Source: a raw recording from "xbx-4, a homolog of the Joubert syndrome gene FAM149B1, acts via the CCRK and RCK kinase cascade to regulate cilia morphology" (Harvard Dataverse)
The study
The authors examine XBX-4, the worm homolog of the Joubert syndrome protein FAM149B1, in sensory cilia. The deposit holds GFP time-lapses of amphid, AWA (head) and phasmid (tail) cilia in wild type and in mutants of dyf-18, which encodes the CCRK kinase, with kymographs and particle velocities.

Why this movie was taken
It is one of several wild-type phasmid recordings, collected to make kymographs of tagged XBX-4. All recordings were deposited, including ones the authors discarded or filed as not moving; which group this one belongs to is not stated. Live tail, single plane, one channel (488 nm). Grey is XBX-4::GFP from the xbx-4 promoter (promoter and tag order inferred from the file name); dendrites and autofluorescence may also show. 128 frames, 0.301 s apart, 0 to 38.2 s; 512 x 512 px, 0.133 µm per pixel. No stimulus recorded; age, immobilisation and orientation unknown. Smoothed, fixed contrast with gamma 0.5, so bright spots may clip; no bleach correction. Probably motion-aligned by the authors: shifting black borders and whole-image jumps or rotations can be artefacts. Material outside the focal plane is not seen.

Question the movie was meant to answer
Where is XBX-4::GFP in wild-type phasmid cilia, and do any particles move along them, in which direction and how fast?

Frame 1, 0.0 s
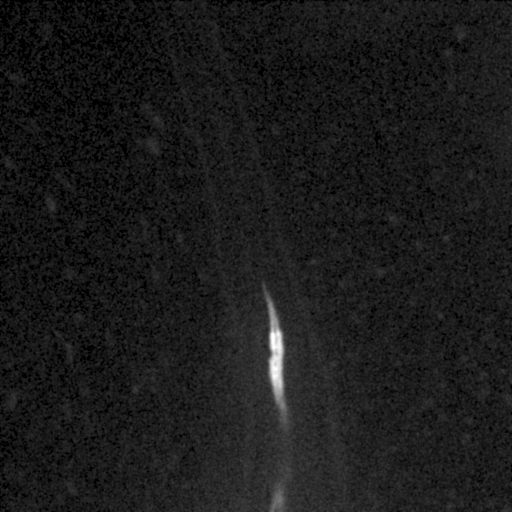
The system is a phasmid, a chemosensory organ in the worm's tail, where the neurons PHA and PHB each send a dendrite that ends in a cilium several micrometres long. These cilia lie side by side in a channel formed by sheath and socket glia. In phasmid cilia generally, kinesin-2 motors carry intraflagellar transport (IFT) trains from base to tip, and dynein-2 returns them, typically at around a micrometre per second. FAM149B1, the human relative of XBX-4, is linked to Joubert syndrome, and CCRK-family kinases such as DYF-18 restrain cilium length. The recording asks whether XBX-4 rides these trains or mostly stays spread along the cilium.

XBX-4::GFP is already concentrated in one slender bundle, strongest over roughly 8 µm, where two closely apposed strands can be made out; these are probably the PHA and PHB cilia. One end narrows to a thin taper beyond an abrupt drop in signal, perhaps a step from middle to distal segments, while the other fades gradually, perhaps into dendrites leaving focus. That polarity is a guess, because no base is marked. The surrounding tail has only faint, diffuse signal, probably autofluorescence; the close-up lies almost entirely outside the body, so its specks are probably debris or bacteria in the medium. Brighter patches within the bundle could be trains or static accumulations; a single frame cannot show transport.

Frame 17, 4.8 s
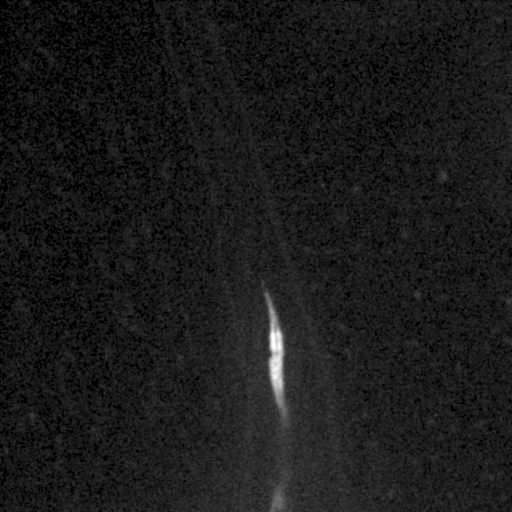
XBX-4::GFP holds its distribution over these five seconds. The step, the thin taper and the fading end all stay put, so most of the protein is in a stable or steadily replenished pool. Within the bright double strand below the step, the pattern of patches is also unchanged: it matches the opening seconds as closely as neighbouring seconds match each other. The texture there is therefore mostly fixed, not a set of trains passing through. No patch can be followed from one position to the next, so neither direction nor speed can be read.

The faint body outline narrows beyond the taper, probably toward the tail tip. Phasmid cilia generally point posteriorly, so this supports the guess that the taper is distal. A persistent dim notch crosses the bundle a few micrometres below the step. It might mark the transition zone, the roughly 1 µm base of the axoneme [PMC3854969], in which case the bright stretch beyond it would be distal dendrite rather than cilium.

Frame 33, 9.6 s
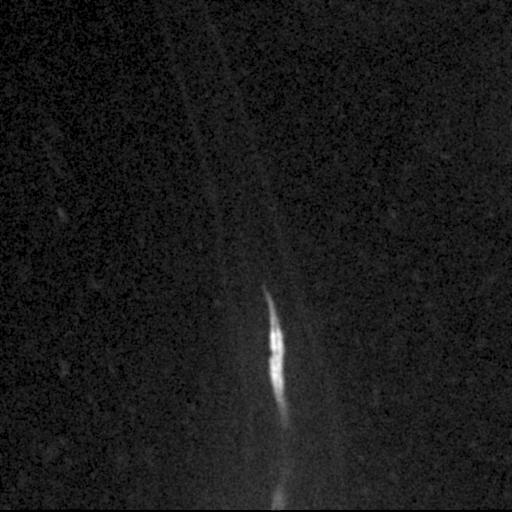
XBX-4::GFP keeps the same steady pattern for another five seconds: taper, double strand, notch and fading end all hold position. The edge at the step looks softer and patches within the double strand differ slightly, but these changes are no larger than the flicker between frames, and none forms a trackable particle. XBX-4 could still ride IFT trains, with a dense stationary pool masking them.

Length helps with anatomy. From taper tip to fading end the labelled bundle spans roughly 19 µm, whereas phasmid cilia are usually about 8 µm, so calling the whole bright double strand cilia now looks wrong. Tip to notch is about 9 to 10 µm, closer to a cilium, which supports the notch as a ciliary base. XBX-4 below it would then fill the distal dendrites, probably including the periciliary region. A faint strand links the fading end to a second, blurred patch further forward, probably dendrite or cell body out of focus.

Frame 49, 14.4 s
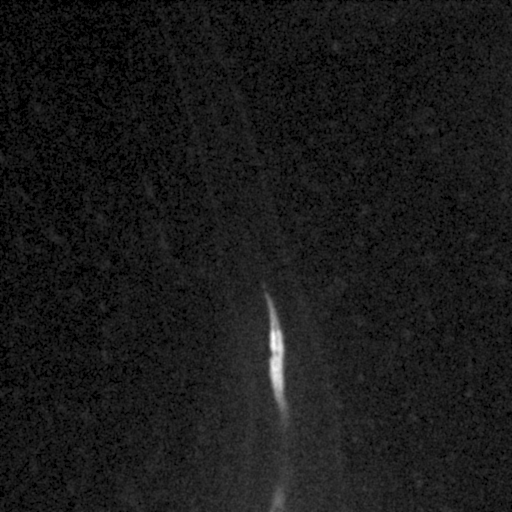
XBX-4::GFP again keeps its layout: taper, step, double strand and notch have not moved, and no particle can be followed along them. The whole bundle has, however, dimmed by about a tenth since the start, well beyond the flicker of about 1% between frames. Taper, double strand and the patch further forward fade together, as gradual bleaching or a slight focus drift would produce. XBX-4 leaving the cilia alone should not dim the dendrites equally, so this is not evidence of export.

Time adds something. At about 1 µm/s, typical of IFT in other work, a train would cover the 9 µm from notch to tip in roughly nine seconds. Over 14 seconds the notch and step have outlasted such a passage, so they are fixed features, not passing trains. Moving XBX-4 could still be hidden in this pool.

The taper beyond the step is about 6 to 6.5 µm. In an 8 µm phasmid cilium [PMC11043347] with a 1 µm transition zone and a middle segment of about 3 µm [PMC3854969], only some 4 µm is left for the distal segment, so my middle-to-distal reading of the step is shaky. The step could instead be the ciliary base, with the double strand being dendrite endings. Without a transition-zone marker, both readings remain open.

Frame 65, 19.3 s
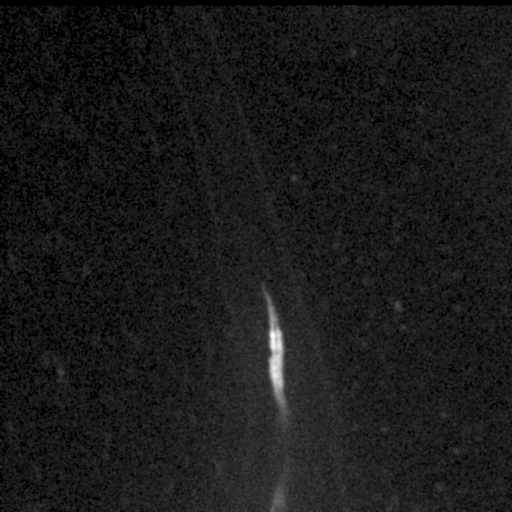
XBX-4::GFP remains in the same steady arrangement halfway through the recording, and no particle can be followed along the bundle in either direction. The slow dimming has continued: the double strand is now about 13% below its starting level, and taper and forward patch have faded with it. Such an even loss fits bleaching or a slight focus drift better than XBX-4 leaving any one compartment.

The double strand and the taper set different limits on transport. In the double strand, regular trains at 1 µm/s adding about 5% to the local signal should be recognisable, and none is. In the taper XBX-4 is sparser and the signal noisier, so a train would have to add nearer 20%. That argues against large, XBX-4-rich trains, but small or closely spaced trains could still blend together.

The notch indents mainly one side of the bundle. It may therefore belong to one neuron's ending, or be a gap where PHA and PHB separate, rather than a base shared by both cilia.

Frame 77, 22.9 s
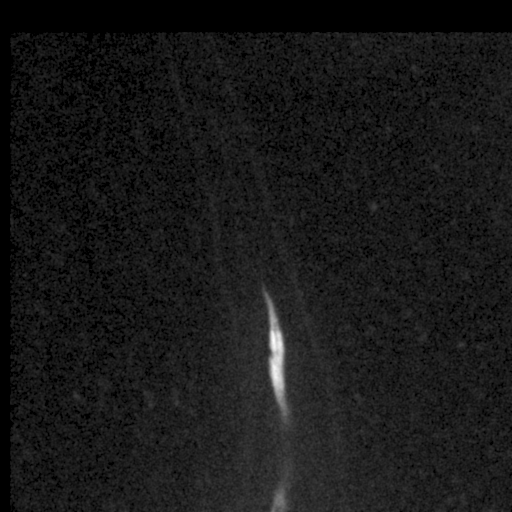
XBX-4::GFP stays in the same fixed layout while the tail itself is probably being displaced. The widening blank margins imply a shift of nearly 4 µm, mainly along the body axis toward the taper, with over half of it in the last 0.6 s. This could be slight backward creeping of the worm or stage drift, but it is not ciliary transport, because the taper, step and double strand travel together as one unit.

The movement also shifts which depth is in focus. After the slow fade, the bundle brightens by about 10% and the patch further forward by about a third at its peak. Signal rising in cilia and dendrites together points to a small roll or focus change, not to XBX-4 arriving in the cilia.

Patches in the double strand look smoother and more elongated now, as they would if movement of nearly 2 µm in one 0.3 s interval smeared the signal.

The notch still cuts one side while signal continues past it on the other, supporting a feature of one neuron's ending or a gap between PHA and PHB. No particle can be followed in either direction.

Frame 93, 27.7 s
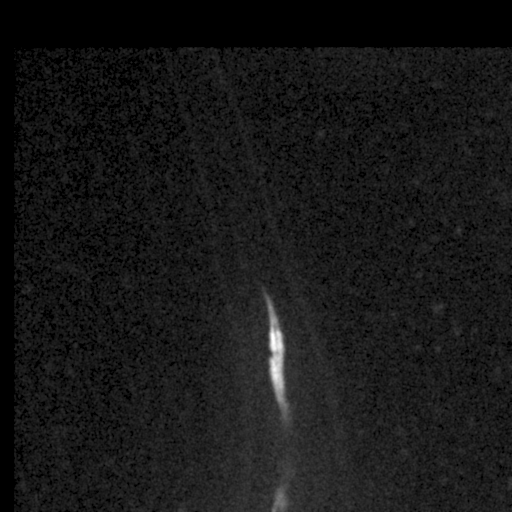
XBX-4::GFP keeps the same distribution while the tail's displacement slows. The blank margins imply a further shift of about 2 µm toward the taper over these five seconds, with about two-fifths of it in the first 0.9 s and slower creep afterwards. At the start of the movement more than half of a nearly 4 µm shift came within 0.6 s. Slow worm movement or stage drift could both explain this.

As the movement eases, the split between the two strands just beyond the notch looks crisper, in the same place. This supports smearing as the reason for the smoother patches at 22.9 s, and suggests that much of this texture reflects fixed anatomy or stable XBX-4 pools rather than trains. A train at 1 µm/s would have travelled nearly 5 µm in this time, yet no patch can be followed convincingly along the strands or the taper. Weak or closely spaced trains remain possible. The bundle fades by about 5% again, most clearly in the taper, while the forward patch holds; bleaching plus a small change of tilt or focus would explain that as well as any XBX-4 loss.

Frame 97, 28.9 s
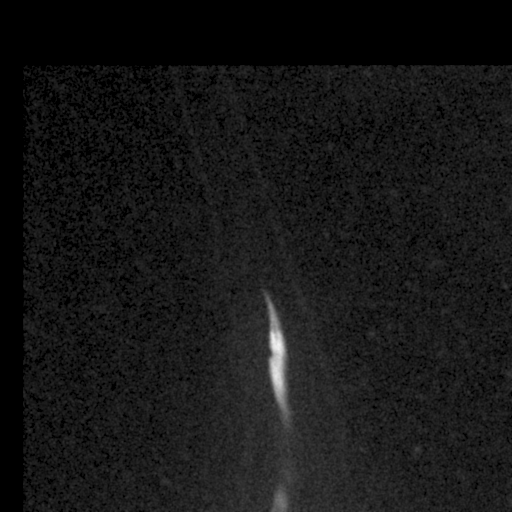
The tail lurches again while XBX-4::GFP keeps its layout. The blank margins imply only about 0.5 µm of creep over the first 0.9 s, then roughly 2 µm within a single 0.3 s step, toward the taper and also sideways. Taper, step, notch and fading end are carried together, so this is displacement of the whole tail rather than transport. The slowing at 27.7 s was therefore only a pause. Such stop-and-go movement fits a twitching worm better than steady stage drift, although a sudden slip of the sample is possible.

The split between the strands beyond the notch, clear until the lurch, blurs as it happens. The strands lie less than 1 µm apart, so the sideways motion could smear them together; a slight roll or focus change could add to this. Before the lurch, no patch visibly advances the micrometre or so expected of an IFT train, but this interval is too short to be a strong test.

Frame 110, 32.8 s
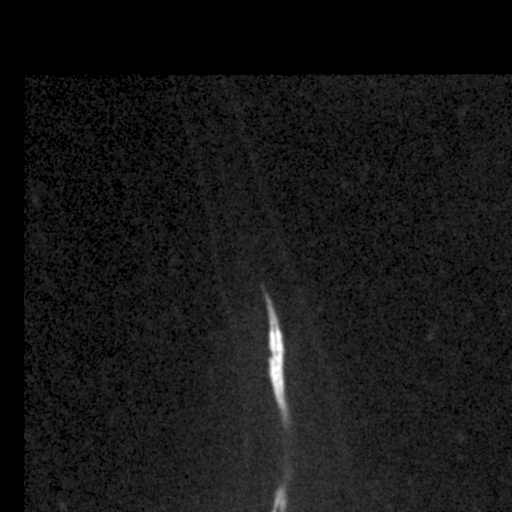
The tail settles after the lurch into a slightly different depth, and XBX-4::GFP keeps its layout. Within about a second the whole bundle becomes nearly 30% brighter and the patch further forward almost doubles at its peak; both stay that way. Taper, double strand and dendrites rise together and at the moment of movement, so the tail has probably rolled or shifted into better focus. XBX-4 could hardly enter all these compartments at once.

The blur at 28.9 s is a separate matter: the two strands beyond the notch separate again within 0.3 to 0.6 s and stay crisp, which fits motion smear. The blank margins imply only about 1.1 µm of further creep toward the taper.

With the strands sharp for over 3 s, a train at 1 µm/s could cross the roughly 3 µm between notch and step, yet no patch advances there in either direction. Most XBX-4 here therefore looks stationary or evenly replenished, though weak or closely spaced trains could still be hidden.

The dark line between the strands reaches into the base of the taper, so both neurons' endings probably continue past the step. The forward patch now resolves into two prongs converging toward the bundle, which suits paired PHA and PHB dendrites better than the out-of-focus cell body allowed at 9.6 s.

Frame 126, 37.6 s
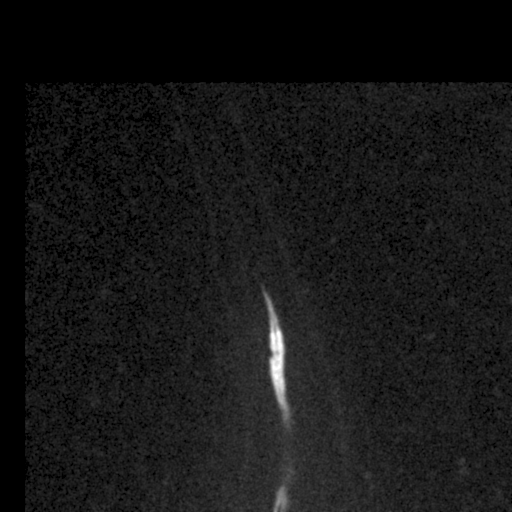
XBX-4::GFP keeps its fixed pool, but the taper now gives the first sign of moving protein. A faint brighter zone, roughly 10% above its surroundings, advances from near the step toward the tip at about 0.7 to 0.8 µm/s. It is clearest from about 35.8 to 37.3 s and lies mainly on one side of the taper, so it may run in one neuron's cilium. Direction and speed suit an anterograde IFT train; in other work, ARL-13 particles in phasmid cilia move tipward at 0.65 µm/s [PMC3854969]. It is one weak event, so I hold it as probable.

The extreme tip also changes. A spot there, set off by a dimmer gap, brightens to roughly twice its usual level near 35 s and fades by about 37 s. This could be XBX-4 delivered to the tip and then carried back or dispersed. The gap did not brighten with it, so general refocusing is unlikely, though a local tilt could contribute. The zone was still about 4 µm short of the tip then, so it did not make the spot.

The tail creeps only about another 1 µm, without a lurch. In the bright double strand no patch visibly advances, and step and notch endure, so most XBX-4 remains stationary or evenly replenished. Where cilium gives way to dendrite is still unresolved.

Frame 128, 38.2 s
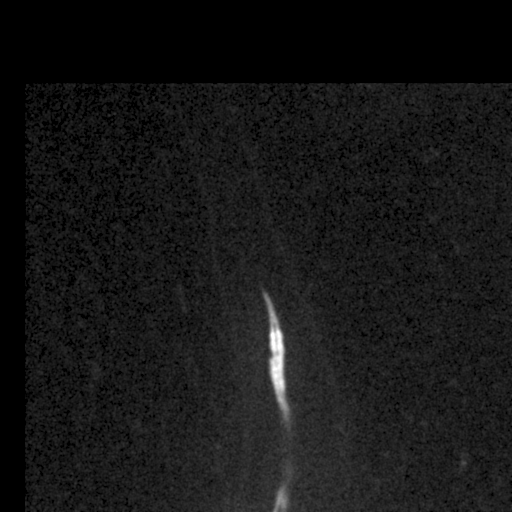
XBX-4::GFP keeps its layout through these last 0.6 s, with taper, step, paired strands and fading end all in place and almost no further tail creep (about 0.15 µm). The taper tip is faint in the final frame, now without the spot that stood out near 35 s. The last small drop is no more than flicker or slight focus change would give, but the loss of the spot itself fits XBX-4 having left or dispersed from the tip. The shallower-looking notch is within flicker, so I would not read it as XBX-4 filling in.

A train at 1 µm/s would travel only about 0.6 µm here, so this interval adds little to the test for transport. The faint zone in the taper has come within about 1.5 µm of the tip and is barely distinguishable, so its arrival is not recorded. The conclusion is that most visible XBX-4 sits in a stationary or steadily replenished pool, with a small fraction probably moving tipward in the taper. A longer recording in this focus would show whether such events recur, and a transition-zone marker would show where cilium gives way to dendrite.

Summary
Phasmid neurons PHA and PHB sense chemicals through cilia at the ends of their dendrites. IFT motors generally build and maintain these cilia by carrying cargo between base and tip. In this tail, XBX-4::GFP fills a bundle about 19 µm long at 0 s, probably both neurons' endings. A bright double strand leads past an abrupt step into a thin taper, probably distal, and fades at the other end, probably into dendrites leaving focus. The bundle exceeds a usual phasmid cilium (about 8 µm [PMC11043347]), so part of the signal is probably dendritic.

XBX-4 kept this layout to 38.2 s, consistent with a stationary or steadily replenished pool. Brightness did not hold: the bundle faded about 15% by 19.3 s, rose about 10% by 22.9 s, and jumped nearly 30% just after 28.9 s. Both rises came as the tail moved, and the forward dendrites brightened too, so they probably report focus; the fade is probably bleaching or focus drift. Net gain or loss of XBX-4 cannot be judged. The blank margins imply about 4.5 µm of displacement by 22.9 s, another lurch at 28.9 s, and about 11 µm in total along the body axis. The strands blurred during lurches and sharpened afterwards.

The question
The movie answers it partly. Location is fairly clear: XBX-4::GFP is concentrated in the paired endings, strongest in the double strand and weaker in the taper (0, 14.4, 32.8 and 38.2 s). Without a transition-zone marker, the boundary between cilium and dendrite stays uncertain.

Movement is probable but barely resolved. After the lurch brought better focus, one faint zone in the taper, about 10% above its surroundings, moved toward the tip at about 0.7 to 0.8 µm/s (about 33 to 38 s, clearest 35.8 to 37.3 s). That suits anterograde IFT. Another wild-type phasmid recording in the set shows similar tipward tracks at about 1.0 to 1.4 µm/s, which supports the reading. I found no convincing return movement and no track in the double strand, where regular trains adding even 5% at 1 µm/s should have shown before 22 s. One event cannot give a reliable speed.

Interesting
1. A spot at the extreme tip brightens to about twice its usual level near 35 s and is gone by about 37 s. It could be XBX-4 delivered to the tip and then removed, or a local tilt. It preceded the arrival of the tracked zone, so would belong to other cargo. Longer recordings in this focus would test it.

2. XBX-4 drops abruptly at the step, and the taper beyond is about 6 to 6.5 µm long. The 3 µm from notch to step matches a phasmid middle segment in other work (about 3 µm [PMC3854969]), with the notch as one neuron's transition zone; but the taper is then long for a distal segment, so the step may be the ciliary base. The step and notch are certain, their identities are not. Transition-zone and tubulin markers would separate these.

3. Signal extends beyond a typical cilium length, and two prongs further forward converge toward the bundle, clearest at 32.8 s. This could be dendritic XBX-4, overexpression or autofluorescence; I favour dendrites, because a dyf-18 recording shows XBX-4::GFP in two clear dendrites. Endogenous tagging and a non-transgenic control would test it, and FRAP would show whether the pool exchanges.

